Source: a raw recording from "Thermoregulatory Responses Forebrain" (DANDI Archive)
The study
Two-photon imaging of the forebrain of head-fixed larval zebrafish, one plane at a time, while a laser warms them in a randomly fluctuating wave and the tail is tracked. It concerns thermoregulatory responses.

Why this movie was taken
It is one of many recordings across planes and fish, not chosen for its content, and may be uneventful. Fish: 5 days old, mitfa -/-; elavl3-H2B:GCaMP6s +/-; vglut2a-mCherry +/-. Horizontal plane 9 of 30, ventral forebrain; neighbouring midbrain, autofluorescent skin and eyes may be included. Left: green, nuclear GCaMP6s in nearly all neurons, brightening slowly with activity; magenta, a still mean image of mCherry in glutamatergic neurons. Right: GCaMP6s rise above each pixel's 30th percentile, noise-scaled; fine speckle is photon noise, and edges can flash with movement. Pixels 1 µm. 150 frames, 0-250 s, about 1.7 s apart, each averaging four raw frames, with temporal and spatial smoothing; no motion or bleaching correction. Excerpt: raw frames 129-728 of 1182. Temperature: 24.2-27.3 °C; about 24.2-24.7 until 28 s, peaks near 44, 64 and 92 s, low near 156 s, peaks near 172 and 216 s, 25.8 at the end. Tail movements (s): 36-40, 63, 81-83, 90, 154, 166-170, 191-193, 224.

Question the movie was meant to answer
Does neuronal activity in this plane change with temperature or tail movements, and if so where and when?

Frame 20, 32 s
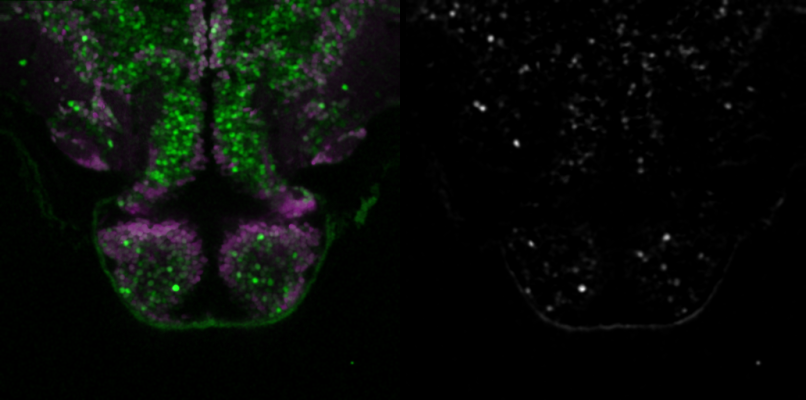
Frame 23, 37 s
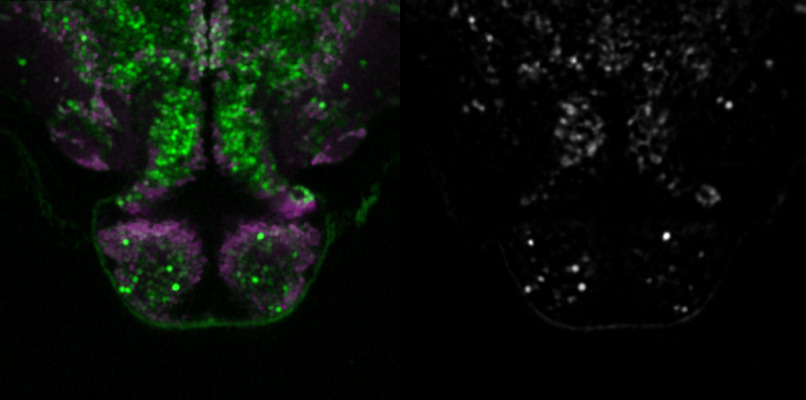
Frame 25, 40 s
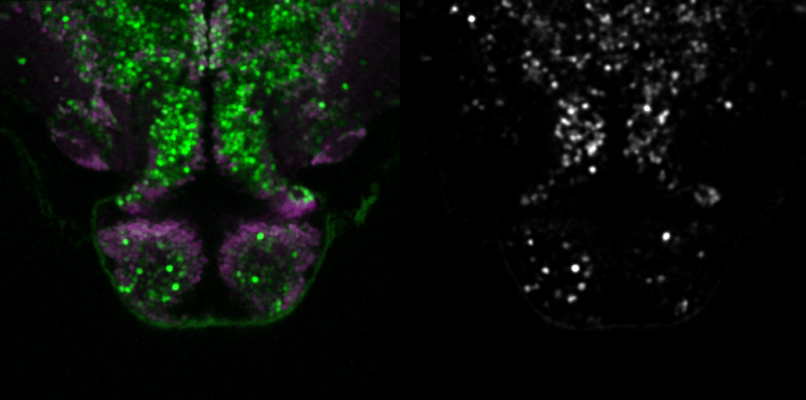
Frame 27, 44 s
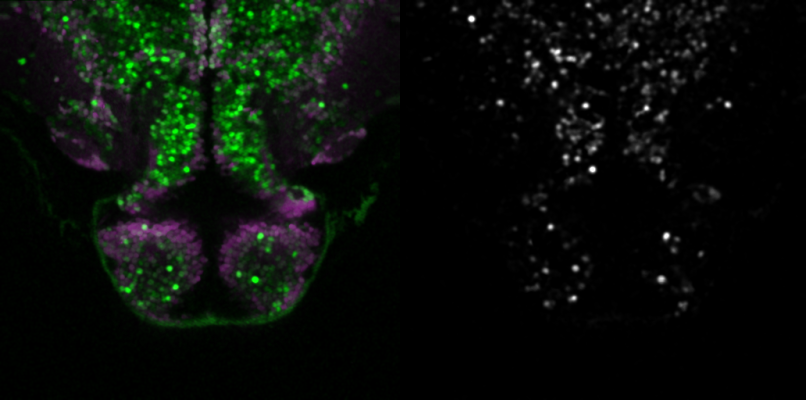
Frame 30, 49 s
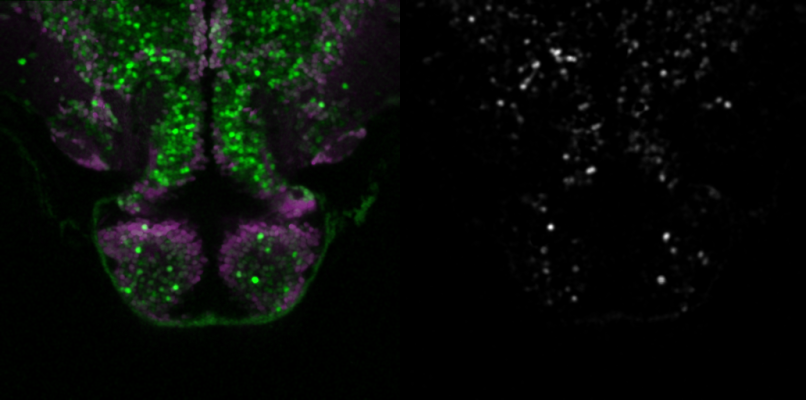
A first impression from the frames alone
Bilateral medial-edge neurons follow falling temperature, not cold. Facing rows of nuclei rise in the cooling phases, including about 22-28, 52-58, 93-121, 137-154 and 221-242 s. They fade when temperature turns upward, and need no tail movement. They were dim during the still colder first 20 s. The repeat, bilateral symmetry, and stable neighbouring nuclei at 106 and 228-242 s make drift unlikely. A compact cooling-rate population here, in columns with little vglut2a-mCherry, is a strong candidate thermosensory cell group. Whether it is new cannot be judged from this movie.

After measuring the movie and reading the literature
Midline brain cells that track recent cooling
In one young zebrafish, 12 of 19 nerve cells measured in two facing rows beside the midline of the forebrain brightened when the fish had just become cooler than some seconds before, rather than when it was simply cold; the same rows could not be checked in other fish.

What could not be tested comes first. No other movie shows this level of the brain, so the paired rows are seen in one fish; no atlas registration was possible; and nothing here shows whether the cells sense temperature or receive the signal.

Within this fish the sighting is real. Of 19 nuclei in the strip beside the midline, 12 (6 of 10 left, 6 of 9 right) follow recent cooling, against 4 of 36 lateral nuclei of the same columns. Nuclei chosen on one half of the clip pass on the other half in 12 of 13 cases, both ways. The rows move together (r = 0.93), while lateral cells flare with tail movements and warming. Most of the 12 cells rise in all eight coolings, though only 7 of 12 in two of them, and 10-12 fall in six of seven warmings. In the seventh warming, 76-91 s, 8 of 12 rise, perhaps partly because the measured window enters the next cooling. Two of ten peaks, at 173 and 198 s, follow bouts instead of cooling.

"Falling temperature, not cold" holds: at 25.3 °C the rows average 1.29 when temperature falls and 0.32 when it rises, though on few frames, and they were dim in the coldest first 20 s. "Cooling rate" fits less well. The cooling at 174-182 s is nearly as steep as the longest one but barely moves them. With model settings chosen inside training data, "below the recent mean" predicts held-out segments at R2 0.85, rate at 0.42. This does not generalise: in other fish only 182 of 440 cells prefer it.

Could processing have made it? I used the left fluorescence panel, so the baseline-subtracted right panel is not the source. Frame averaging and smoothing blur time by a few seconds but cannot make two rows differ from their neighbours. There are no duplicate frames; 0.7% of samples are saturated, which would clip peaks rather than create them. In-plane drift is excluded (partial r 0.73-0.88); small z-motion is not directly measurable. The excerpt holds only eight coolings and hides earlier temperature history.

Low vglut2a-mCherry, stressed by the reader, is not distinctive: 9 of 12 responders are low, but so are 28 of 36 neighbours. I lean to prethalamus over preoptic region, by inference.

Other fish also contain cooling-related cells (5 of 5 movies), and 44 of 56 responders in this plane lie outside the strip. The source paper, which I opened, already reports a forebrain-enriched slow cooling class (PMC10310322). What remains is the paired midline location, in one fish.

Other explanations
Drift, focus or heating expansion (3%): y-drift r = -0.13, x-drift 0.18, sharpness 0.09, skin 0.17; partial correlations stay 0.73-0.88; lateral neighbours behave differently. The source used scan stabilisation. Residual z-motion cannot be measured in one plane.
Absolute cold cells (2%): cold-level R2 -0.62; dim in the coldest first 20 s.
Cooling-rate cells with slow calcium (15%): held-out R2 0.42 in this fish, but rate does about as well in other fishes' cooling cells. Disfavoured here only; slow nuclear GCaMP6s could lengthen responses.
Tail movement or rest state (5%): dips at 166 and 191 s and peaks at 173 and 198 s sit near bouts, perhaps from neighbouring cells; yet 12 of 12 cells fall in the 119-127 s warming with no bout, and bouts add little (0.74 to 0.76).
Chance match of a slow fluctuation (3%): circular shifts up to 0.60, other fishes' temperatures up to 0.54, against 0.88. Only eight coolings, so a limited test.
Direct heat effect on GCaMP brightness (1%): changes reach over 100% and are confined to some nuclei.

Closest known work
PMC10310322 (opened): nearest. Same: slow cooling-driven neurons enriched in forebrain, same dataset, fish line and stimulus. Differs: pooled by four major brain divisions; no compact bilateral midline group in the text read. Left as new: only the location and the left-right pairing, in one fish.
Haesemeyer et al. 2018 and 2019 (not opened; cited inside PMC10310322): zebrafish neurons computing rate of temperature change, and neurons integrating temperature fluctuations.
Palieri et al. 2024 (not opened, not found by search; known here only as cited in PMC13121368, opened): preoptic area contributes to homeostatic navigation based on deviation from optimal temperature. May overlap if this site is preoptic.
PMC10611468 (opened): review; cool-responsive neurons in mammalian thalamus; different species and nuclei.
PMC7182431 (not opened; abstract only): molecular basis of cold sensitivity in mammalian preoptic neurons.

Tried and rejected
- Broad medial regions with a 3.5 s filter gave only r = 0.46-0.48; slower filters or a lag were needed.
- An early rate-based count was weak: 10 of 40 nuclei in a wider zone, against a circular-shift 95th percentile of 3 and maximum of 6; 33 in the whole plane against 22 and 28.
- Recent means of 30-90 s were worse than 10-20 s.
- Medial boxes in other movies, placed by eye on different levels: mean r -0.08 to 0.00 in four fish, 0.39 left and 0.12 right in rec_15976484.
- 'Recent mean beats rate' as a general rule: rejected, 182 of 440 cells in other fish.
- Low mCherry as a mark of this group: rejected, neighbours are equally low.
- A guessed id for the 2018 paper was wrong.

